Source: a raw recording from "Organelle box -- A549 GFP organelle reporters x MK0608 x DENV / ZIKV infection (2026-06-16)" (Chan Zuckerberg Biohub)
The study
Live human A549 lung adenocarcinoma cells, carrying one GFP organelle marker and one mCherry virus reporter, are filmed with or without dengue or Zika virus, and with MK-0608 (an inhibitor of viral genome replication) or its solvent DMSO.

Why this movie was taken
It is one of 16 fields of dengue virus plus 30 uM MK-0608; companion wells are dengue with DMSO and uninfected with either. Fields may overlap and are not independent replicates. Top left: GFP-SEC61B (endoplasmic reticulum). Top right: label-free phase, one plane. Bottom left: mCherry pAL40, a dengue infection sensor; from general knowledge, such sensors sit on the endoplasmic reticulum and enter the nucleus when cut by the viral protease. Bottom right: merge, GFP green, mCherry magenta. Four frames, at 0, 6, 12 and 18 h after the first; filming began a few hours after virus was added, dose not given. 0.353 µm per pixel. Spinning-disk confocal; GFP is a maximum projection that may miss part of the cell depth. Gamma 0.7, fixed contrast; bright parts can saturate. No bleaching, drift or focus correction. Cells can move, divide or detach unseen between frames.

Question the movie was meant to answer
In dengue-exposed cells given MK-0608, do the sensor's distribution, the endoplasmic reticulum or the cells change over 18 h, and how?

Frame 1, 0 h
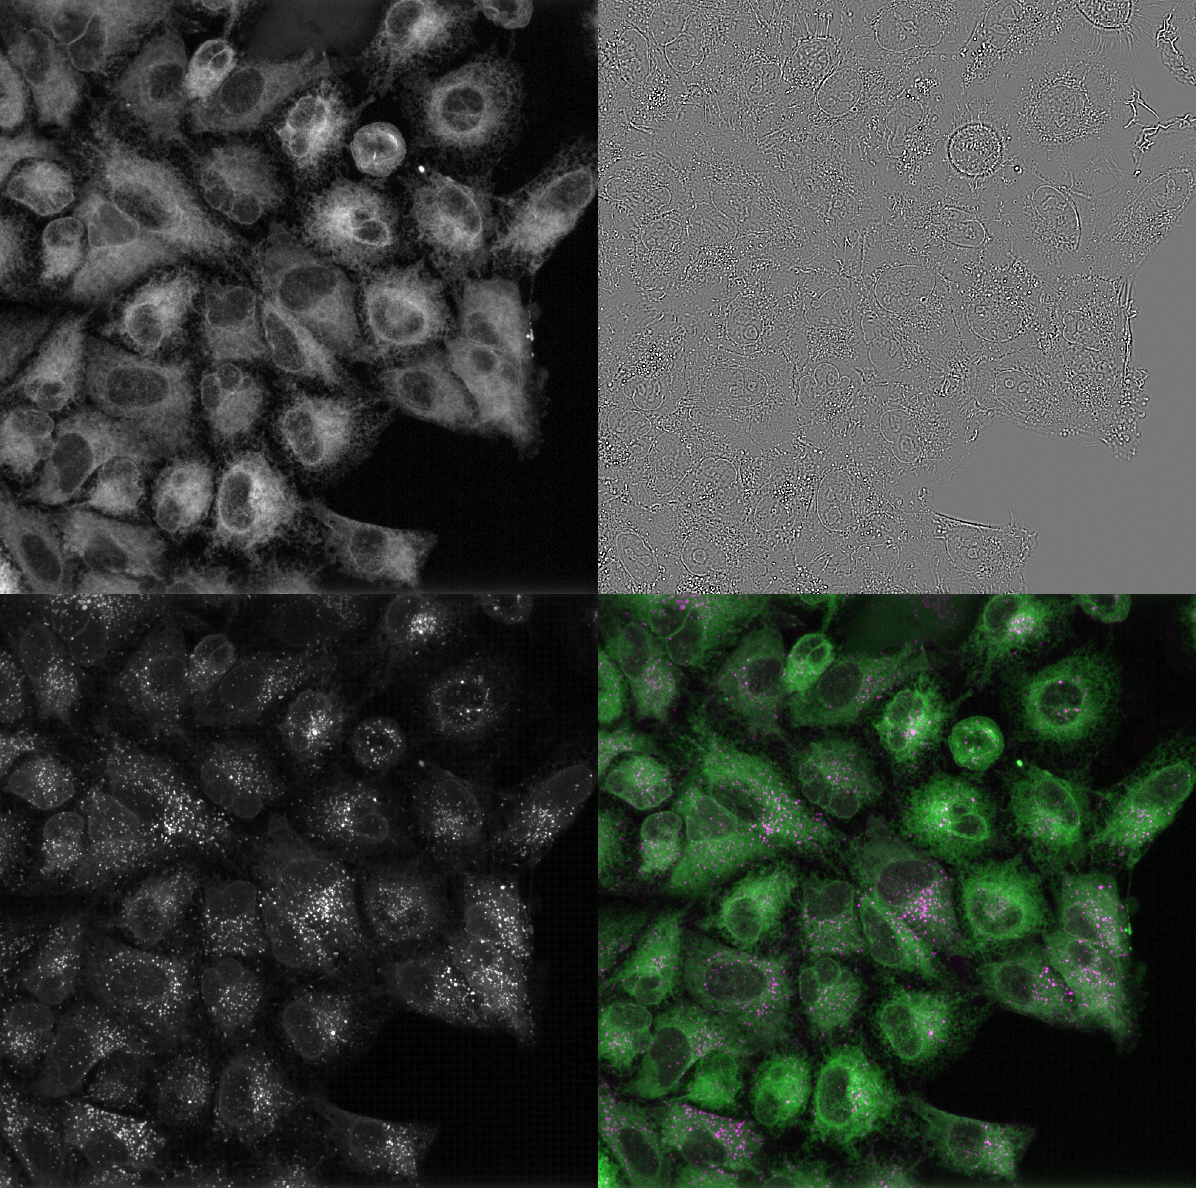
These A549 cells carry a marker for the membrane system dengue depends on. SEC61B belongs to the translocon, the channel that threads new proteins into the endoplasmic reticulum (ER). Dengue's RNA is translated there into a polyprotein, which the viral NS2B-NS3 protease helps cut, and the genome is copied on remodelled ER membrane. MK-0608, a nucleoside analogue, should stop viral polymerase from extending RNA. Incoming genomes could still make a little protease, but without amplification few cells should cut enough sensor to send mCherry into their nuclei.

At this start, a few hours after virus addition, the ER looks largely intact: it outlines the nuclei, is densest beside them, and thins into a peripheral network. The dense zones probably reflect thicker cell centres, though early viral remodelling cannot be excluded. The sensor shows a faint ER-like haze and nuclear rims plus many cytoplasmic puncta, often clustered beside the nucleus. These are probably lysosomes holding degradation-resistant mCherry, or sensor aggregates. No nucleus is clearly filled, so there is no sign of widespread cleavage yet, which fits early infection, drug block or no infection. Most cells are spread in a patchy sheet, several with lobed nuclei; one rounded cell may be in mitosis or detaching.

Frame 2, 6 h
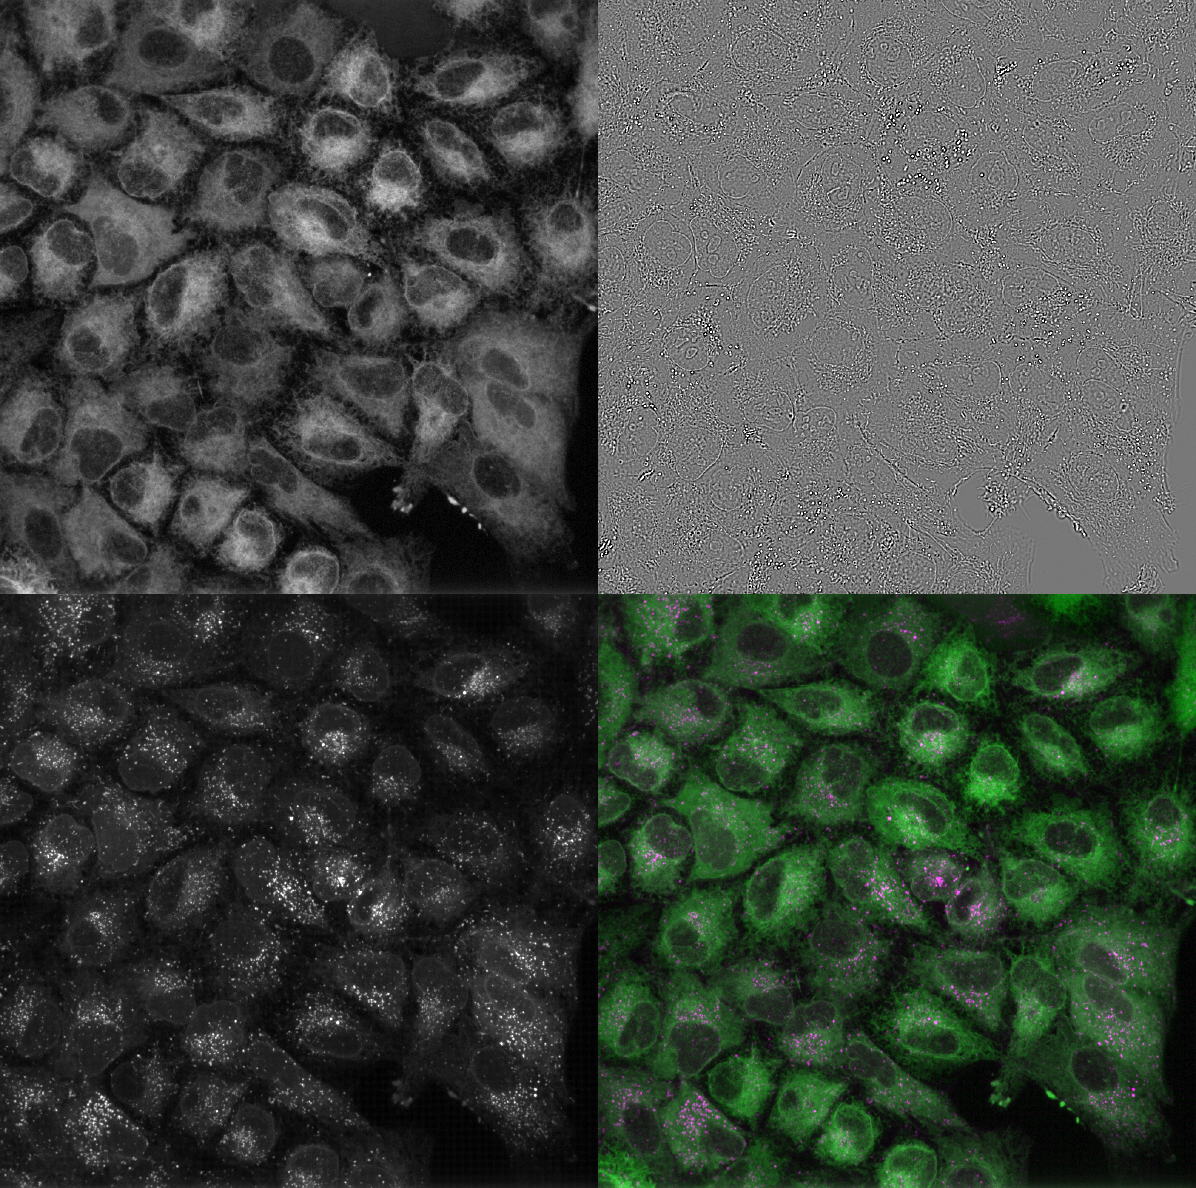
The cells keep moving, spreading and probably dividing, with no sign that dengue protease has become widespread. The sheet has advanced into much of the bare area along its open edge, where broad, thin cells now lie, so their motility and adhesion still work. The rounded cell can no longer be picked out; whether it divided, respread or detached was missed in the 6 h gap. Two small neighbouring cells share weak SEC61B and strong sensor puncta, like a large cell seen nearby at 0 h, so they may be its daughters.

Sensor puncta still cluster beside nuclei while the nuclei stay comparatively dark, so little sensor appears to have been cut. The ER remains continuous around nuclei and lacy at the edges; its dimmer look in the spread cells probably reflects thinner cytoplasm or lower expression. This fits MK-0608 blocking genome amplification, but also low infection or protease still too scarce to detect; the untreated dengue wells are needed to tell these apart.

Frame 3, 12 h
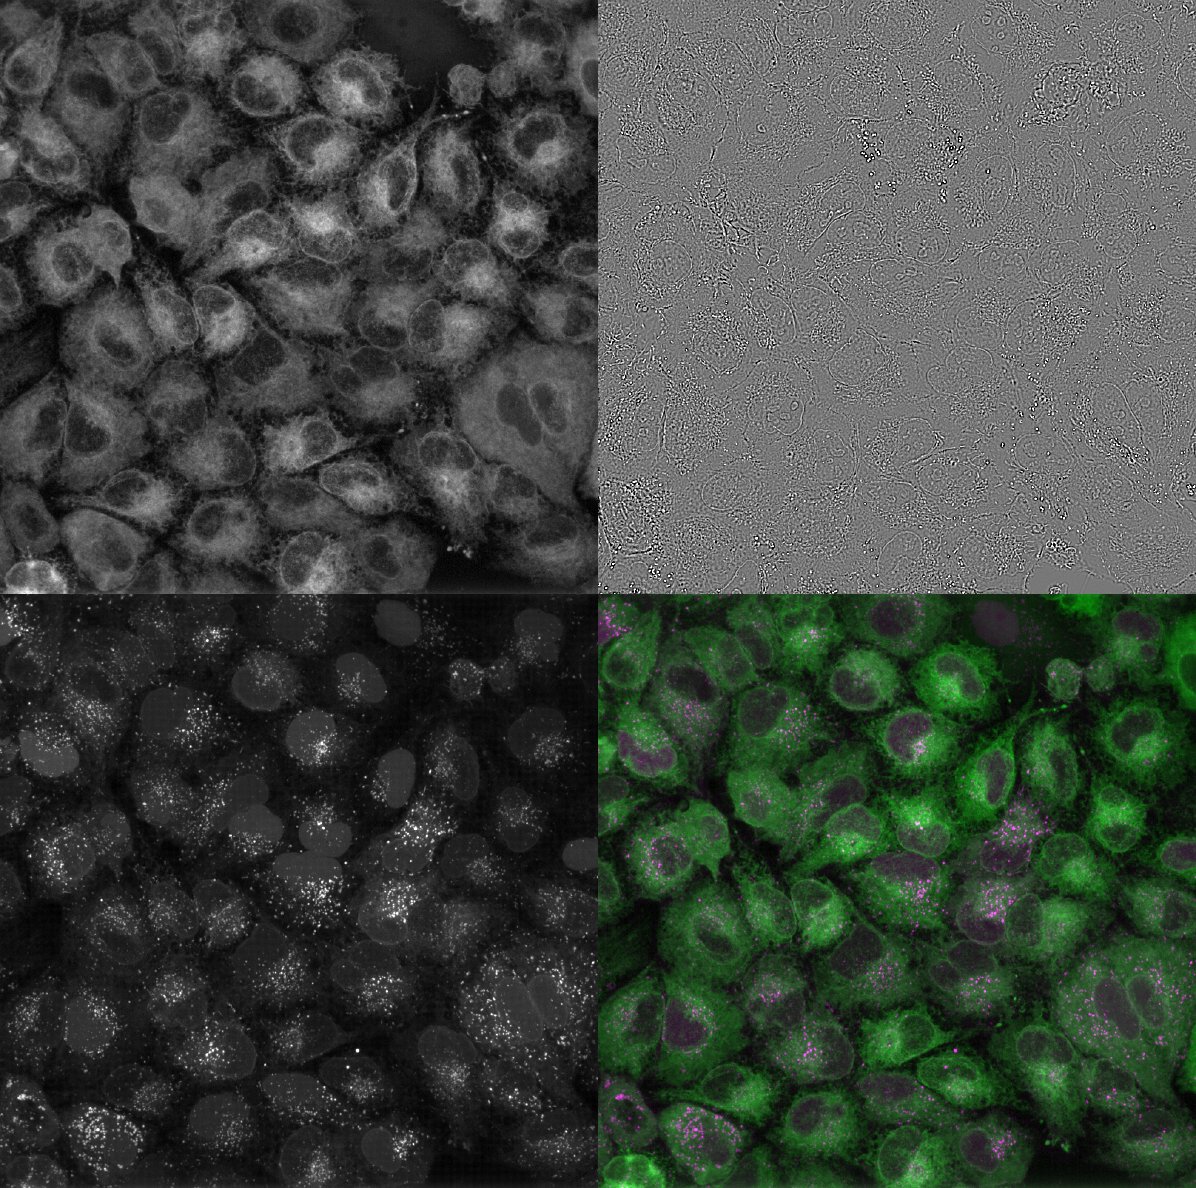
The dengue sensor has begun to release mCherry into nuclei, weakly and in a minority of cells. Nuclei that were no brighter than the ER haze around them at 6 h now carry a smooth glow: about nine clearly and ten more faintly, in a field of some fifty cells, including one with almost no visible SEC61B. The likeliest cause is viral protease passing a detectable level, with the uneven response reflecting different viral loads or infection timing. Cleavage by host enzymes alone is unlikely, because at this same hour one uninfected field given the drug and one given solvent show no clearly filled nucleus. So MK-0608 has not kept protease below detection: replication may be only partly blocked, or incoming genomes may have supplied enough. The drug may still slow it, since in two dengue fields without drug 40 or more nuclei are already clearly filled; but so are about 33 in another field of this drug-treated well, so the delay here is partly local.

The puncta persist, consistent with a lysosomal or aggregated pool that cleavage does not mobilise. The ER keeps its nuclear rims and lacy edges, without the compact juxtanuclear masses that about twenty cells per field already show in dengue without drug. The sheet has filled most of the gap. Two small, rounded, joined bodies could be a dividing or a dying cell.

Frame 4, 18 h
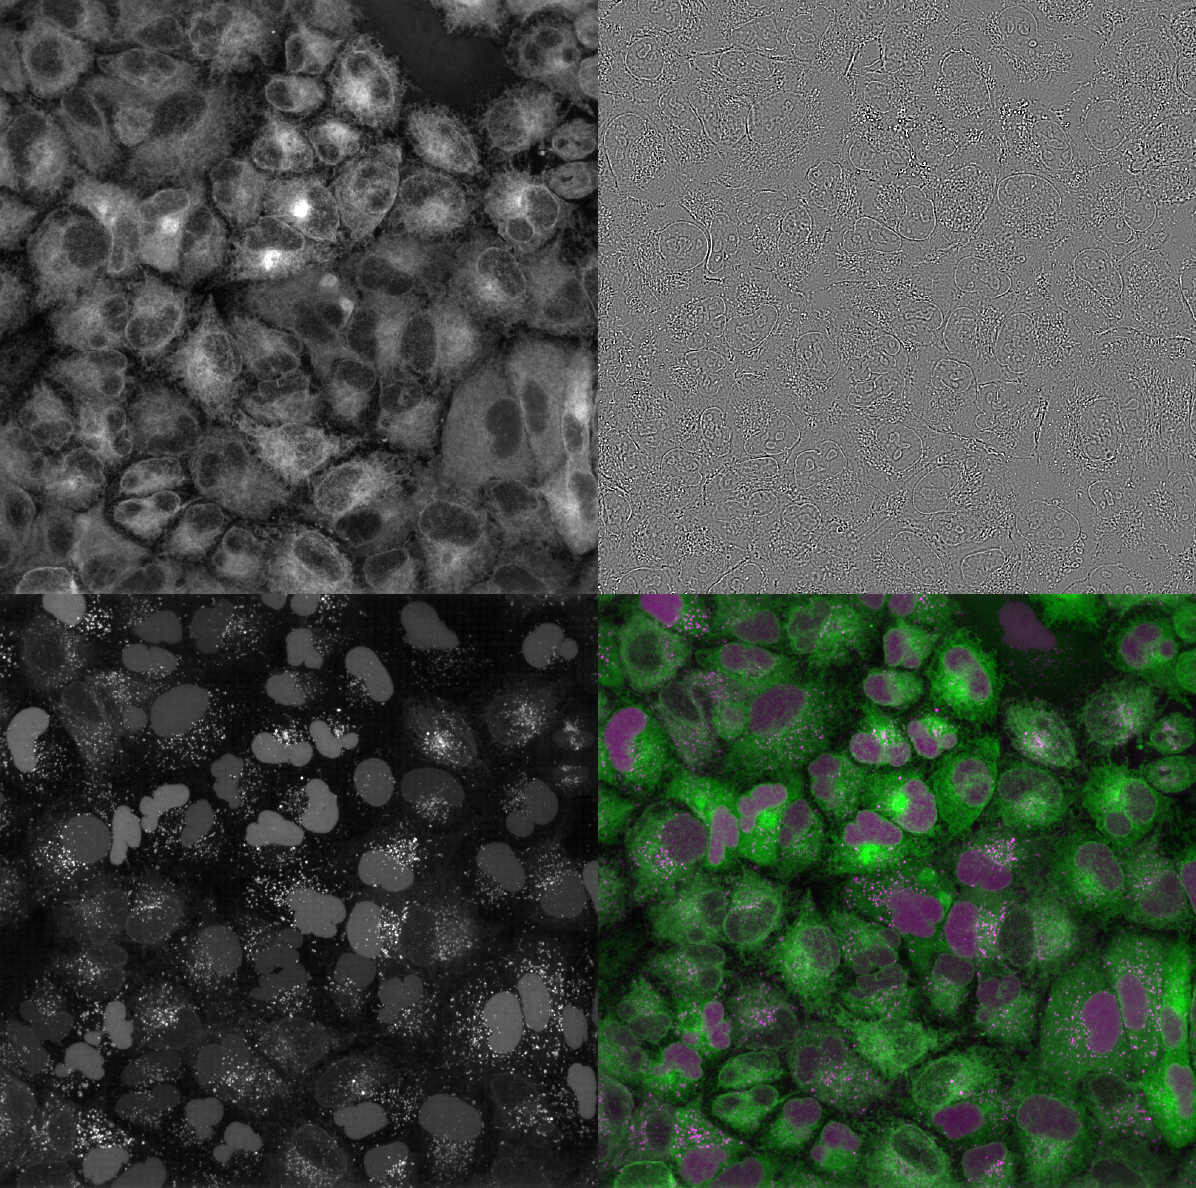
Sensor cleavage has spread and deepened: most nuclei now hold mCherry, about 49 clearly against nine at 12 h, and many are far brighter. In two large neighbouring cells the nuclear signal has roughly doubled; a boundary in the ER now runs between their nuclei, so they are separate cells responding alike. The nucleus of the cell nearly lacking SEC61B has also brightened. Around the brightest nuclei the sensor's ER haze and nuclear rim have faded, as expected if the ER-bound pool is being used up, while puncta remain. Because released mCherry accumulates, steady protease activity could produce this rise without more protease. Uninfected fields with or without the drug still show no clearly filled nucleus, so viral protease is the likely cause.

The ER responds in only a few cells. About three have gathered SEC61B into a compact mass beside an indented, strongly mCherry-filled nucleus. Zika virus is known to concentrate ER beside the nucleus into replication compartments [PMC10754076]. Two dengue fields without drug show roughly thirty and forty such masses at this hour, uninfected fields none. Some cells therefore probably support productive infection despite MK-0608, making my incoming-genomes explanation less likely for them; in most, enough protease was made to cut the sensor without this ER change.

Other cells keep dim nuclei and a lacy ER, so the response remains uneven. Two small adjacent cells with shrunken, irregular nuclei have probably just divided. The sheet survives without obvious mass death.

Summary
Dengue builds its replication sites on the ER, the membrane marked here by SEC61B. Its protease should cut the ER-bound sensor and send mCherry into the nucleus, while MK-0608 should limit genome copying and so protease supply. At 0 h and 6 h the sensor formed a faint ER-like haze and juxtanuclear puncta, nuclei stayed comparatively dark, and the ER was lacy. Cells moved and spread into bare area. By 12 h about nine nuclei clearly held diffuse mCherry and ten more held it faintly. By 18 h about 49 did, many brightly, while the sensor's ER haze faded around the brightest nuclei. About three cells had then gathered SEC61B into compact masses beside indented, mCherry-filled nuclei. The likeliest sequence is protease accumulating past detection between 6 and 12 h, with cleaved mCherry building up as the ER-bound pool was used, and ER remodelling visible in a small minority. Puncta persisted throughout, probably as a lysosomal or aggregated pool. The sheet stayed largely intact through 18 h, without obvious mass death.

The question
Largely answered for this field. The sensor clearly changed: no nuclei were clearly filled at 0 and 6 h, a minority at 12 h, and most at 18 h, with brightness uneven between cells. The ER stayed mostly reticular, with dense juxtanuclear SEC61B masses in about three cells at 18 h. Cells migrated and closed most of the gap. One uninfected field with the drug and one with solvent had no clearly filled nuclei at any time, so the cleavage is very probably viral and 30 uM MK-0608 did not fully block protease production. In two dengue fields without drug, 7 to 14 nuclei were clearly filled by 6 h and 40 or more by 12 h, and about 30 to 40 cells had ER masses at 18 h. The drug therefore seems to delay sensor release modestly and to suppress ER remodelling strongly. A second field of this well was nearer the untreated timing (about 33 clearly filled at 12 h) but had only two ER masses at 18 h. With one or two fields per well and no replicate wells, the delay is tentative and the ER difference firmer.

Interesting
1. Sensor release and ER remodelling come apart under MK-0608: most nuclei fill by 18 h, yet compact SEC61B masses are about ten times rarer than in dengue without drug. Sensor cutting may need little protease, since each enzyme cuts many molecules, whereas the masses may need abundant viral proteins or RNA copying; alternatively they simply appear later. In another sensor line, dengue's nuclear signal and perinuclear ER intensity rose together without drug [PMC9640912]. High confidence in the difference between these fields, low in the cause. Test with longer filming, a dose series, and NS3 and dsRNA staining.

2. Puncta persist in cells whose nuclei fill and whose ER haze fades, so the punctate pool seems largely separate from the cleavable one. mCherry is known to stay fluorescent in lysosomes [PMC3931630]. High confidence that puncta persist, also in uninfected cells; moderate that they are lysosomal. Test with LAMP1 staining, a cleavage-resistant sensor and photobleaching.

3. Cells in the same drug-treated well fire at different times: at 12 h this field had about nine clearly filled nuclei and another field about 33. Local viral dose, cell density or drug uptake could differ. High confidence in the difference, low in the cause. Test by counting all fields of the well and tracking single cells at shorter intervals.

